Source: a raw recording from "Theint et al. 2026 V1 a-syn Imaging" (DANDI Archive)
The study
Lewy body dementias involve alpha-synuclein aggregates in cortical neurons and impaired visual perception. Thy1-jRGECO1a mice were injected in primary visual cortex (V1) with alpha-synuclein pre-formed fibrils, which seed aggregates, or a control solution, then imaged awake through a cranial window over the following months, to ask how the pathology affects spontaneous and visually evoked activity.

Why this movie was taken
It is one of many recordings across mice, months and viewing conditions. Mouse 973, awake and head-fixed, faces a black screen 2 months after injection; no visual stimulus is listed, and the file does not say which injection it received. Two-photon imaging of upper-layer V1. jRGECO1a, a red calcium indicator, brightens when neurons and their processes fire; it does not report aggregates. Left: fluorescence. Right: dF/F in the same field against each pixel's 30th percentile, 0% black to +74% white, smoothed, dim pixels damped; faint flickering grain is photon noise. Pixels 1.1 µm; 150 frames, 0.4 s apart (four 10 Hz frames averaged), a 59.6 s excerpt. Sideways motion was aligned; motion in depth and bleaching were not corrected. Single spikes and brief events are blurred by averaging.

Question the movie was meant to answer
Without a visual stimulus, which cells or processes change in brightness, when, how often, and are they independent or synchronous?

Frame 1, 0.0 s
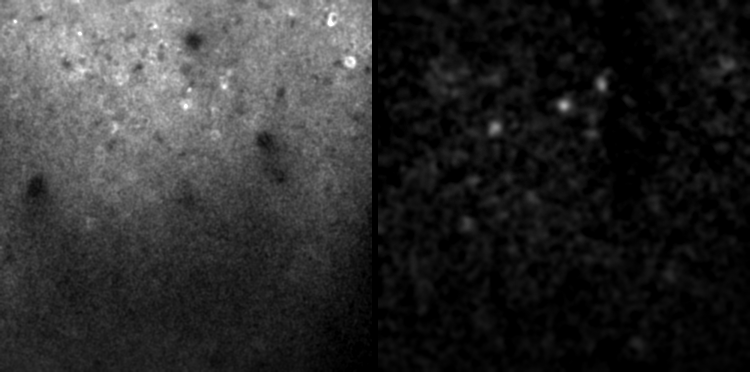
Excitatory pyramidal neurons and their tangled dendrites and axons make up most of the labelled tissue in this upper layer of V1, since Thy1 drives jRGECO1a mainly in such cells. When a neuron fires, calcium enters through voltage-gated channels and the indicator brightens within tens of milliseconds, then fades over several hundred milliseconds as calcium is pumped out. Even without a visual stimulus, awake V1 stays active through recurrent circuits, arousal and movement. Alpha-synuclein aggregates could disturb this ongoing activity, but the injection here is unknown, so one recording cannot show such an effect.

At this moment the network looks mostly quiet, with sparse activity. Three compact, roughly soma-sized sites have raised dF/F and each coincides with a bright structure in the fluorescence, so they are probably cell bodies or thick processes carrying calcium from recent firing. A single frame cannot show whether they fire together. The surrounding neuropil shows no coherent rise. Two very bright ring-like cells have little or no matching dF/F, so high resting fluorescence does not itself mean firing. The large dark patches are probably blood vessels, which lack indicator. Tissue in the dimmer half gives weaker signal, so silence there is less certain.

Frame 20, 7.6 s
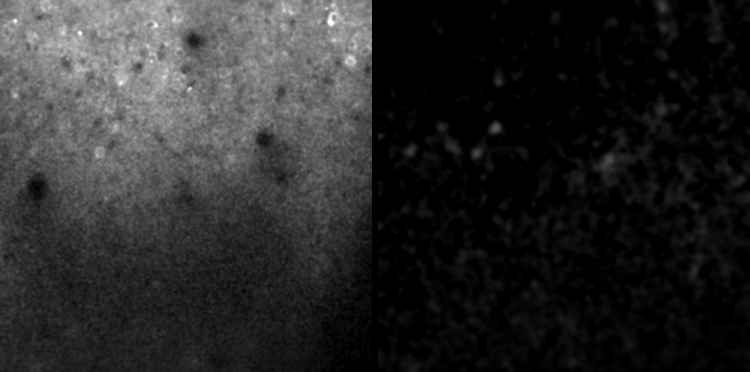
Individual pyramidal neurons, or parts of their processes, are active in brief turns rather than as one group. Of the three sites active at the start, one climbs to the top of the dF/F scale at 0.4 s, and all three are near baseline by 1.2 s, which fits a short burst followed by calcium clearance. That cell flares again just as strongly at 2.8 s, a second of the three recurs at 2.4 s beside a different site, two other sites brighten strongly at 4.0 s, and a ring cell nearer the dimmer tissue fires at 4.8 s. The third original site returns at 4.4 and 6.8 s and is weakly active now. The shifting partners argue against these three being locked together. Recurrent input and local inhibition probably decide which cells reach threshold.

The neuropil also fluctuates: nearly the whole field sits at or below baseline at 1.2 s, then the brighter half rises diffusely by 2.4 to 2.8 s, while later rises are mostly weaker. Shared input to many dendrites and axons, perhaps linked to arousal, could cause this, but a change in collected light could too, so it is not yet evidence of synchronous firing.

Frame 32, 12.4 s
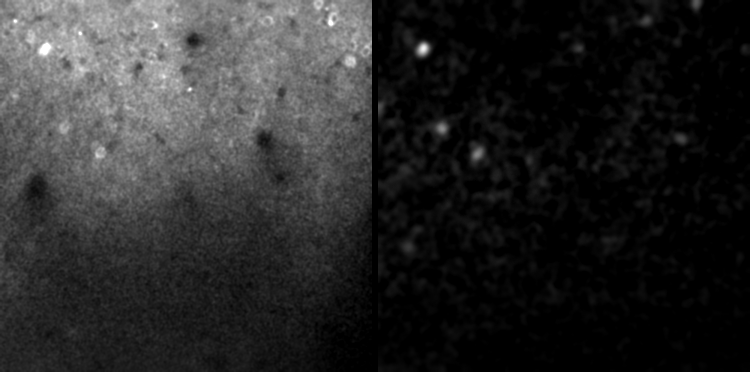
Individual pyramidal cells keep taking turns, and one now gives the strongest transient of this interval. That cell, in the brighter tissue, goes from baseline at 11.6 s to near the top of the dF/F scale at 12.4 s, probably because a burst of spikes let in calcium faster than it could be cleared. Two other active sites match rings in the fluorescence, which supports calling them cell bodies: indicator fills the cytoplasm around a darker nucleus.

One ring cell was weakly active at 7.6 s, returns by 11.6 s and stays bright now, so its firing probably continued or repeated. The other also overlapped with it at 7.6 s but is not raised at 11.6 s. Two overlaps hint at shared input, yet the offset argues against strict locking.

Neuropil rises diffusely at 8.4 s, is nearly silent at 10.8 s, and rises weakly now. Fluctuating shared input remains plausible, but depth motion is not excluded.

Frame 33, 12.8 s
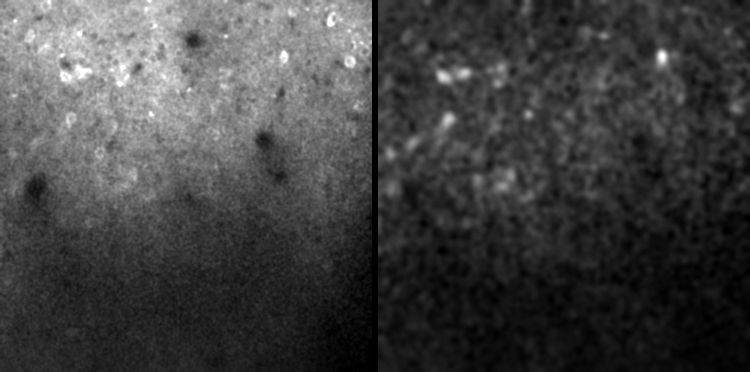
A broad burst of activity recruits cells and neuropil together here. Within 0.4 s neuropil dF/F rises from about 1% to 16% across the brighter tissue, while a different set of rings and bright bodies lights up, including a neighbouring pair and an isolated cell. About seven sites are raised above their surroundings, against a usual two. Shared input, perhaps with arousal or movement, could recruit them at once.

The imaged plane looks steady: the unlabelled holes left by vessels and dark cell bodies keep their contrast, and the two resting-bright edge cells keep their outlines. Refocusing of a micron or so cannot be excluded, but a different layer of cells has not come into view. The strongest cell of 12.4 s has meanwhile fallen to about a third of its signal. That is compatible with calcium clearance, because jRGECO1a in lightly anaesthetised Thy1 mice loses half its signal in about 110 to 180 ms [PMC6181368]. One member of the pair was already active at 4.8 s, so its reappearance fits a cell that fires repeatedly, and the turn-taking of earlier frames gives way here to a brief grouped event.

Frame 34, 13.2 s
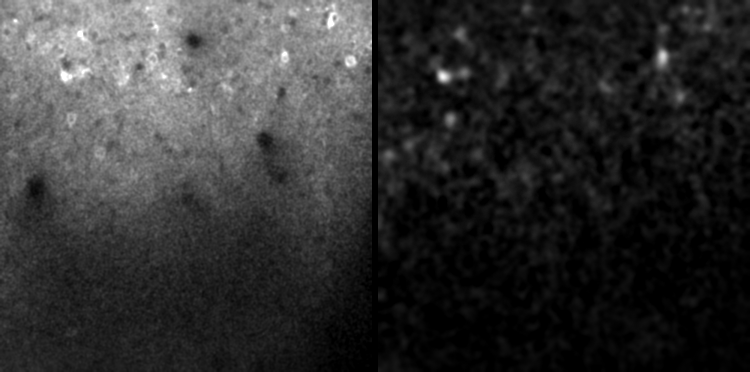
The grouped event is already breaking up, as each cell's calcium falls at its own pace. Neuropil drops from about 16% to 6% within 0.4 s, which fits clearance after a brief, weak input to many fine processes. The unlabelled holes and the resting-bright edge cells are unchanged, so nothing suggests that the tissue has moved to another depth.

The neighbouring pair now separates: one member strengthens further while the other fades to a weak signal. Continued spiking in one cell and silence in the other would do this. The isolated cell also stays bright and remains visible in the fluorescence, so lingering or renewed calcium is plausible there. The elongated structure below the pair dims and loses its tail, probably a dendrite whose small volume clears calcium quickly. The shared onset at 12.8 s and the different endings suggest a common input that each cell then follows for a different time, rather than tight spike-by-spike synchrony.

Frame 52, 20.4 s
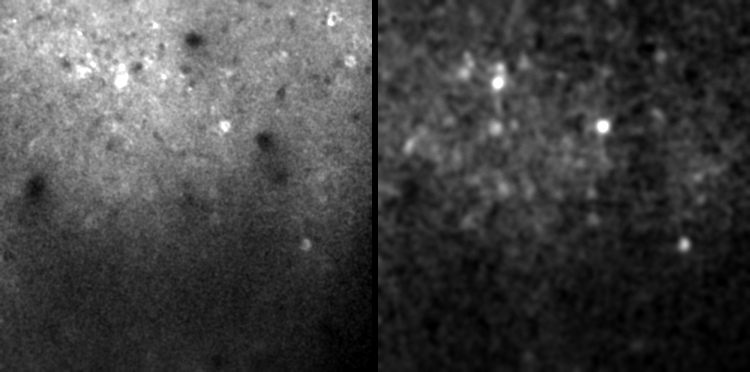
Many pyramidal cells become bright together at 20.4 s, and this follows a gradual build-up. Most of the field sits at or below baseline at 19.2 s, neuropil then climbs to about 5%, 12% and 17% over the next three frames, and about nine sites stand out above their surroundings at the peak. Three compact sites, each matching a body or ring in the fluorescence, have strong dF/F; one lies in the dimmer tissue, so activity can be detected there. Shared input, perhaps with arousal, could recruit cells and neuropil this way. The edge cells and the unlabelled holes keep their shapes, so a change of plane does not explain it, and this is a good candidate for loosely synchronous firing.

Before that, activity was sparse and staggered. The two sites that persisted at 13.2 s fade stepwise and are nearly gone by 14.4 s, as clearing calcium should. A cell beside a resting-bright edge cell then flares, halves by 15.2 s and is gone by 15.6 s. Another site, bright at 14.4 s, recurs at 18.0 s without that partner, while a cell at the tissue edge is raised at 16.8 and 18.0 s. Their different timing supports largely independent firing between broader events.

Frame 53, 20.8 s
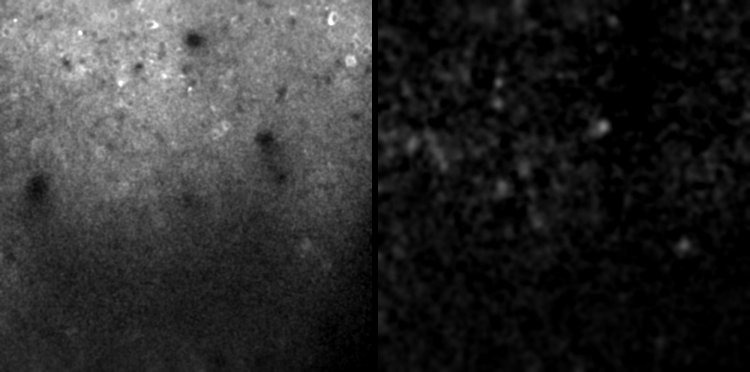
The group activity of 20.4 s now decays, as calcium clears from cells and neuropil together. The cell near the vessel and the one in the dimmer tissue fall to a little under half within 0.4 s, and neuropil drops to near baseline. That pace is not too fast for clearance: jRGECO1a in lightly anaesthetised Thy1 mice loses half its signal in about 110 to 180 ms [PMC6181368].

The anatomy supports the same reading. The bright body near the vessel becomes a dim ring in exactly the same place, and a faint ring touching it, seen poorly beside its glare, can now be made out. The edge cells and unlabelled holes are unchanged. The thin process below the brightest cell, probably a dendrite, also largely disappears, perhaps because its small volume clears fast. So the tissue probably stayed in place, and several cells and the neuropil really rose and fell together within about a second. What drove them is not visible here; movement or arousal is a guess.

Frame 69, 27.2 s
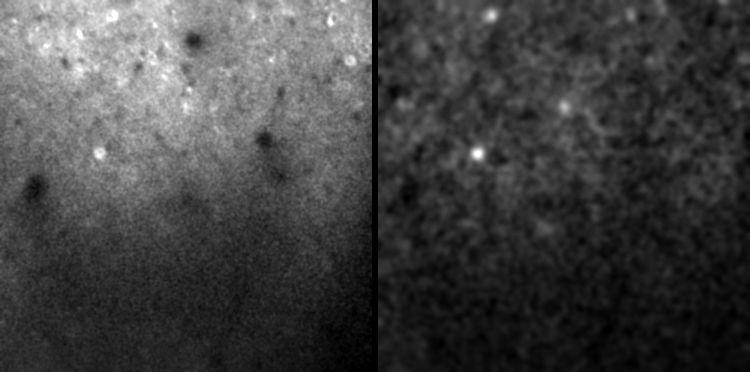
Individual pyramidal cells mostly fire at different times between two grouped rises, at 23.2 and 27.2 s. From 20.8 to 26.0 s the far-edge ring cells keep their outlines. In the adjoining ring pair, one member is raised at 20.8 and 22.8 s and its neighbour at 25.2 s. In between, at 23.2 s, both members flare together with a bright body about 45 µm away and several other sites, about eight in all, while neuropil reaches about 10%. By 23.6 s most have fallen sharply and by 24.0 s the field is nearly silent. A cell beside a resting-bright edge cell then flares alone at 24.8 s.

At 27.2 s two bright ring cells coincide with a jump in neuropil from about 2% to 16%. The stronger one fired around 12 s and was raised again at 22.8 to 23.6 s, always as the same ring in the same place, so a new burst of spikes is the likeliest reading. The edge cells and unlabelled holes have not changed, which leaves little support for a depth shift. Shared input, perhaps with arousal, may be recruiting cells on top of their separate firing.

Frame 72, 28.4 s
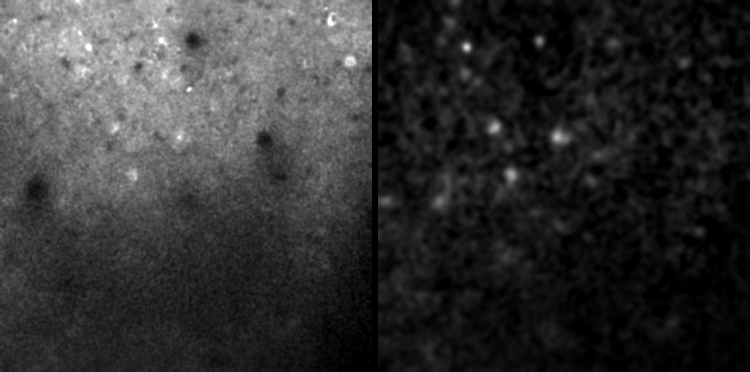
The tissue enters a more active period, with different pyramidal cells firing in quick succession while neuropil stays high. At 27.6 s about ten sites brighten as neuropil reaches about 20%, the strongest grouped rise so far. The strongest cell of 27.2 s keeps about a fifth of its signal by 27.6 s, within the range of clearance for Thy1-jRGECO1a, whose half-decay was 110 to 180 ms in lightly anaesthetised mice [PMC6181368]. A ring beside the far-edge cells peaks at 27.6 s, holds most of its signal at 28.0 s and fades to a thin, dim outline by 28.4 s, a graded course expected of calcium. The edge cells and unlabelled holes stay the same, so these changes are mainly activity.

A body in the lower part of the brighter tissue peaks at 28.0 s and fades to a dimmer spot with a thin tail, perhaps its dendrite. By 28.4 s neuropil has fallen to about 6%, and three other bodies, with a small spot nearby, share moderate dF/F on that quieter background. So cells are recruited in overlapping groups whose membership changes within a second; movement or arousal could drive this, but neither is recorded.

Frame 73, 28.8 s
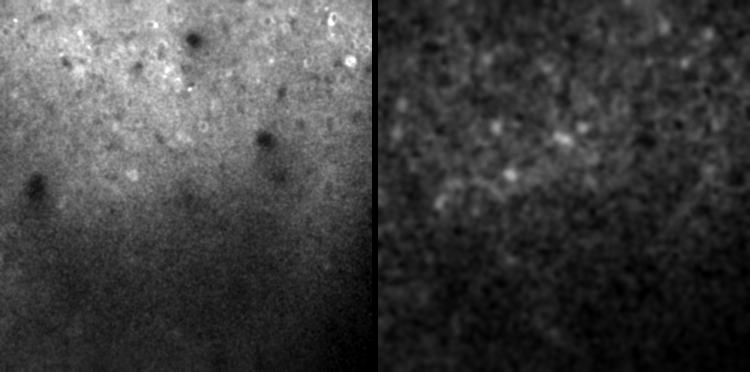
Neuropil brightens again at 28.8 s, from about 6% to 16%, so the active period continues with diffuse input to many processes even as several compact sites fade. Two small structures that stood out at 28.4 s, probably processes or small parts of cell bodies, lose almost all their dF/F within 0.4 s, as small volumes that clear calcium fast could do. A faint new ring beside the strongest site of 28.4 s probably marks another cell beginning to fire. The unlabelled holes and the resting-bright edge cells are unchanged, so the neuropil rise is unlikely to be refocusing, though a change in collected light is harder to exclude.

The three bodies that shared moderate dF/F now diverge. The one nearest the dimmer tissue keeps its fluorescent outline and much of its signal. Another fades to a little over half, and the strongest weakens while an adjoining structure brightens beside it, so the signal seems to stretch sideways. The lower body with the thin tail keeps fading, compatible with calcium clearance. They were briefly active together, but they do not decay in step, which argues for overlapping rather than tightly synchronous firing.

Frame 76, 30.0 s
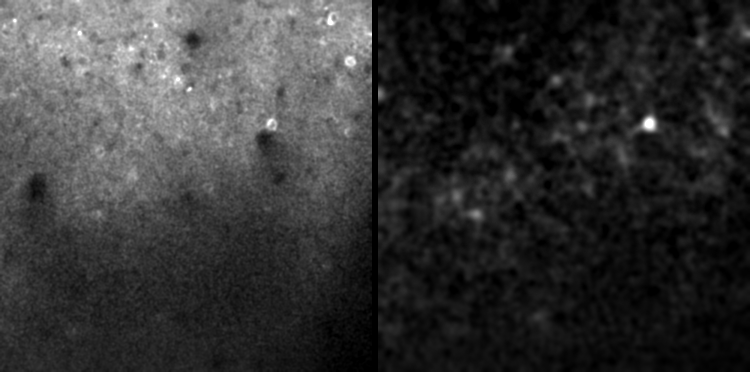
Different pyramidal cells fire in succession, and one beside a vessel stands out at 30.0 s. Another cell, seen earlier at 20.4 s, nears the top of the dF/F scale again at 29.2 s, keeps about a third of that by 29.6 s and is near baseline at 30.0 s, the stepwise decay expected as calcium clears. A cell in the dimmer tissue, which had also been active at 20.4 s, rises with it and halves by 29.6 s. Two cells sharing a second event hints at common input.

The vessel-side cell appears at 29.6 s and becomes a strong ring by 30.0 s while neuropil falls from about 14% to 6%, so diffuse brightening does not explain it. A burst of spikes adding calcium over two frames is the likeliest cause, since the unlabelled holes show no change of plane. Staggered peaks such as this one argue against a single synchronous event, even within this active period. The body nearest the dimmer tissue loses its signal by 29.2 s, as lingering calcium from 28.4 s should, and faintly regains it at 30.0 s, perhaps with new spikes.

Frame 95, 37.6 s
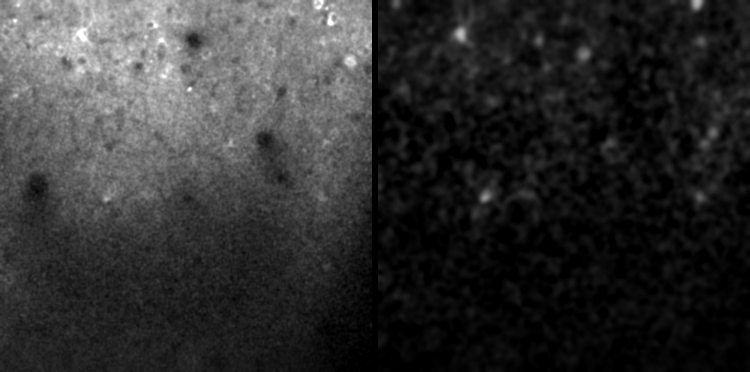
The active period peaks once more and then gives way to sparse firing. At 30.8 s about ten sites and the neuropil, near 15%, are raised together, while the vessel-side cell fades stepwise from 30.4 s and is nearly gone by 31.2 s, as calcium clears. Neuropil then falls, and from 32.8 s the field is mostly quiet. One neighbouring pair is raised repeatedly: its upper member is strongest at 30.8 s, both are moderate at 33.6 s, and the lower one keeps a faint signal at 35.2 s, when the rest of the field is below baseline. Repeated firing is plausible there, perhaps from shared local input.

The low level at 35.2 s, about a tenth under the typical brightness, could be a lull in neuropil calcium or a loss of collected light; the signal alone does not decide. At 36.8 s another body flares alone and fades. By 37.6 s four or more scattered sites are raised with little neuropil. One is a body with thin radiating processes, probably a pyramidal soma and its proximal dendrites. Another is a ring at the tissue border beyond the C-shaped cell, faintly seen at 11.6 and 12.4 s. The plane looks steady, so these are probably real, separate firings.

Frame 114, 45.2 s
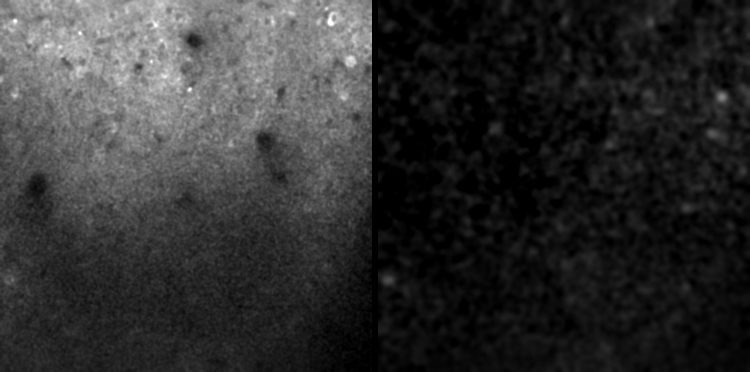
Pyramidal cells fire as a brief group at 38.8 s, fall into a deep lull, and then one cell gives a strong isolated transient. At 38.8 s about seven sites brighten with the neuropil, including a ring-like cell near the dimmer tissue that was also active at 4.4 s. Its signal steps down at 39.2, 39.6 and 40.0 s, an orderly decay that favours calcium clearing after real firing, while a neighbouring pair in the brighter tissue grows stronger at 39.2 s and then fades.

The whole field then sinks to its lowest point, about 17% under its typical brightness at 40.4 s. Neuropil calcium could fall this far after a group event, or collected light could drop; the far-edge cells keep their outlines, so refocusing is the less likely cause. Neuropil rises again at 41.6 s. The ring-like cell fires once more at 43.2 s. At 43.6 and 44.0 s a ring cell reaches the top of the scale on a quiet background, halves by 44.4 s and is gone by 45.2 s. It is the same ring, in the same place, that fired around 12 s and at 27.2 s. Its graded fade fits clearance, and its solitary burst supports independent activity.

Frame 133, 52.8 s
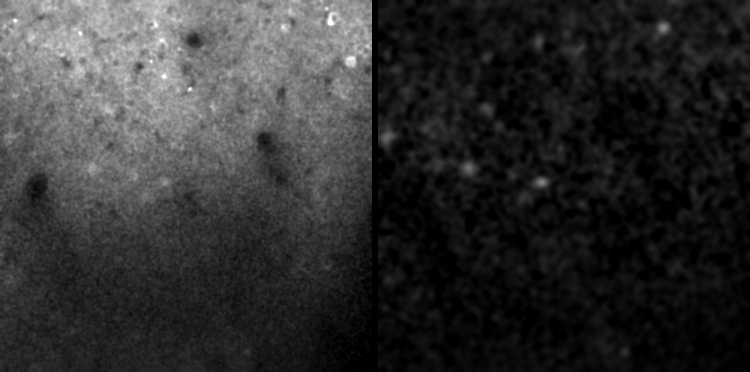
Pyramidal cells keep firing sparsely, with one brief grouped rise around 48.8 s. Two widely separated bodies are bright at 46.4 s while most of the field is below baseline, so diffuse brightening cannot explain them. Both are gone by 47.6 s, allowing time for calcium clearance. The below-baseline phase at 47.6 s may be a lull in neuropil calcium or a drop in collected light; the signal alone cannot separate them.

At 48.4 s neuropil rises, and at 48.8 s the ring cell that burst at 44.0 s is strong again, with several weaker sites. It fades to about half by 49.2 s, when a neighbour nearer the dimmer tissue takes over as the brightest, so even this grouped rise has an order within it. The edge cells and the unlabelled holes are unchanged, so shared input is a plausible cause.

That ring cell is quiet by 50.4 s, while a weaker site strengthens beside a neighbour and is weakly raised again at 52.8 s. Now a few scattered bodies lead, one already faint at 51.6 s. Overall, staggered firing predominates in this interval, with one loose grouping of cells and neuropil.

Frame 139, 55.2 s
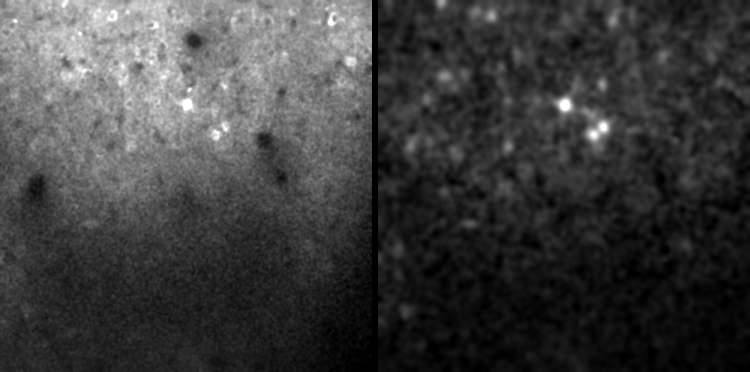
Three neighbouring pyramidal cells, or parts of them, end this interval strongly active together, and they are the same three that flared together at 23.2 s. One is faint at 54.4 s, strong at 54.8 s on a quiet background and still strong at 55.2 s, a build-up that fits repeated spikes adding calcium faster than it clears. The structure touching it, and a very bright body about 45 µm away with short radiating processes, jump to full strength only at 55.2 s. All three return at the same positions and with the same shapes as before, the body bright and branched, the touching pair as rings, and the unlabelled holes show no change of plane. Shared input to a small local ensemble is therefore plausible, although each member has also fired without the others.

Earlier activity is staggered. A cell near the C-shaped edge cell peaks at 53.2 s, and at 53.6 s most of the field falls below baseline. At 54.0 s neuropil rises to about 11%, and the ring cell of 44.0 and 48.8 s is bright again, weaker at 54.4 s and gone by 54.8 s, compatible with calcium clearance. Local, partly overlapping activity is well supported here.

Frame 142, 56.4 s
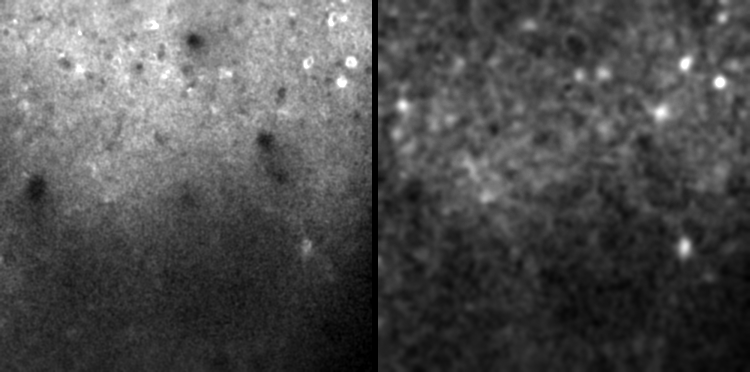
Pyramidal cell activity spreads to other, widely spaced cells as the three-cell cluster of 55.2 s breaks up unevenly. By 55.6 s the very bright body has lost about 40% of its signal above its surroundings, and it is near their level by 56.0 s. One member of the touching pair is already gone at 55.6 s, faster than the body but possible for a brief burst with this indicator. The other stays strong, peaks again at 56.0 s and fades by 56.4 s. Shared input at 55.2 s followed by separate endings remains plausible.

A cell in the dimmer tissue, also active at 20.4 and 29.2 s, builds from moderate at 55.6 s to strong at 56.0 and 56.4 s while its surroundings stay dark, so repeated spikes are plausible. A body beside a resting-bright edge cell is strong from 55.6 s; it is the cell that flared at 14.4 and 24.8 s, so real firing is the likeliest cause.

At 56.4 s the ring beside the edge cells returns as at 27.6 s, several other sites brighten, and neuropil climbs to about 24%. About eleven sites are now raised. Their onsets are staggered, but arousal-related or other shared input could be raising the whole network.

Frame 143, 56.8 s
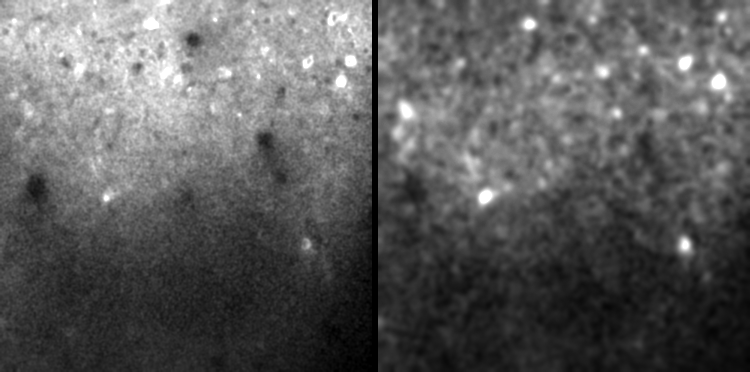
The network reaches the strongest activity so far in this excerpt. Neuropil dF/F climbs to about 33% and about twelve sites stand out even above that raised background. Within 0.4 s a compact structure bordering the dimmer tissue goes from faint to near the top of the dF/F scale, as a burst of spikes can do because calcium enters quickly. Another cell near the tissue edge strengthens and stretches, and a third body fills in and brightens. One strong site of 56.4 s has faded meanwhile, so not all cells follow the same course.

The cell in the dimmer tissue stays strong and now shows a clearer ring, supporting a cell body with sustained calcium. The ring beside the edge cells and the body beside the resting-bright cell also persist. The resting-bright cell itself is raised now and looks like a filled disc because it has brightened, so its change of outline is poor evidence of movement. Only a few unlabelled holes have changed, far too little for a new plane. Neuropil has been building for more than a second, so this is best read as a broad rise in network drive, perhaps with arousal, that recruits cells one after another.

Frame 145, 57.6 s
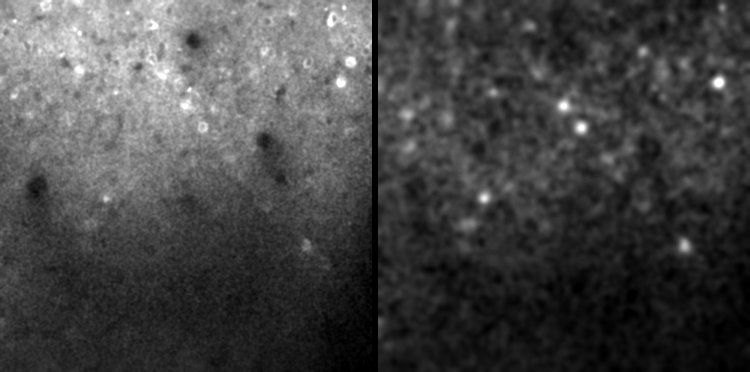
Several pyramidal cells active at 56.8 s lose calcium signal gradually while two neighbours take over, so activity again overlaps without moving as one. The structure bordering the dimmer tissue and the cell within that tissue stay strong at 57.2 s, then weaken at 57.6 s but remain in place. This graded decline fits calcium clearance after real firing. The ring beside the edge cells also fades in steps while leaving a faint outline, and the body beside the resting-bright cell persists. Neuropil falls more slowly, from about 33% to 25% and 18%, so the network drive is easing over a second rather than switching off.

A sharp ring cell in the brighter tissue appears at 57.2 s and remains at 57.6 s, when a body beside it brightens as neuropil falls. That body belongs to the cluster of 55.2 s, and the ring sits where a faint ring was seen at 28.8 s, so both are cells already known from this plane. Local shared input could recruit them in sequence. A slight change of depth cannot be excluded here, but most unlabelled holes look the same, so the onsets are probably real firing.

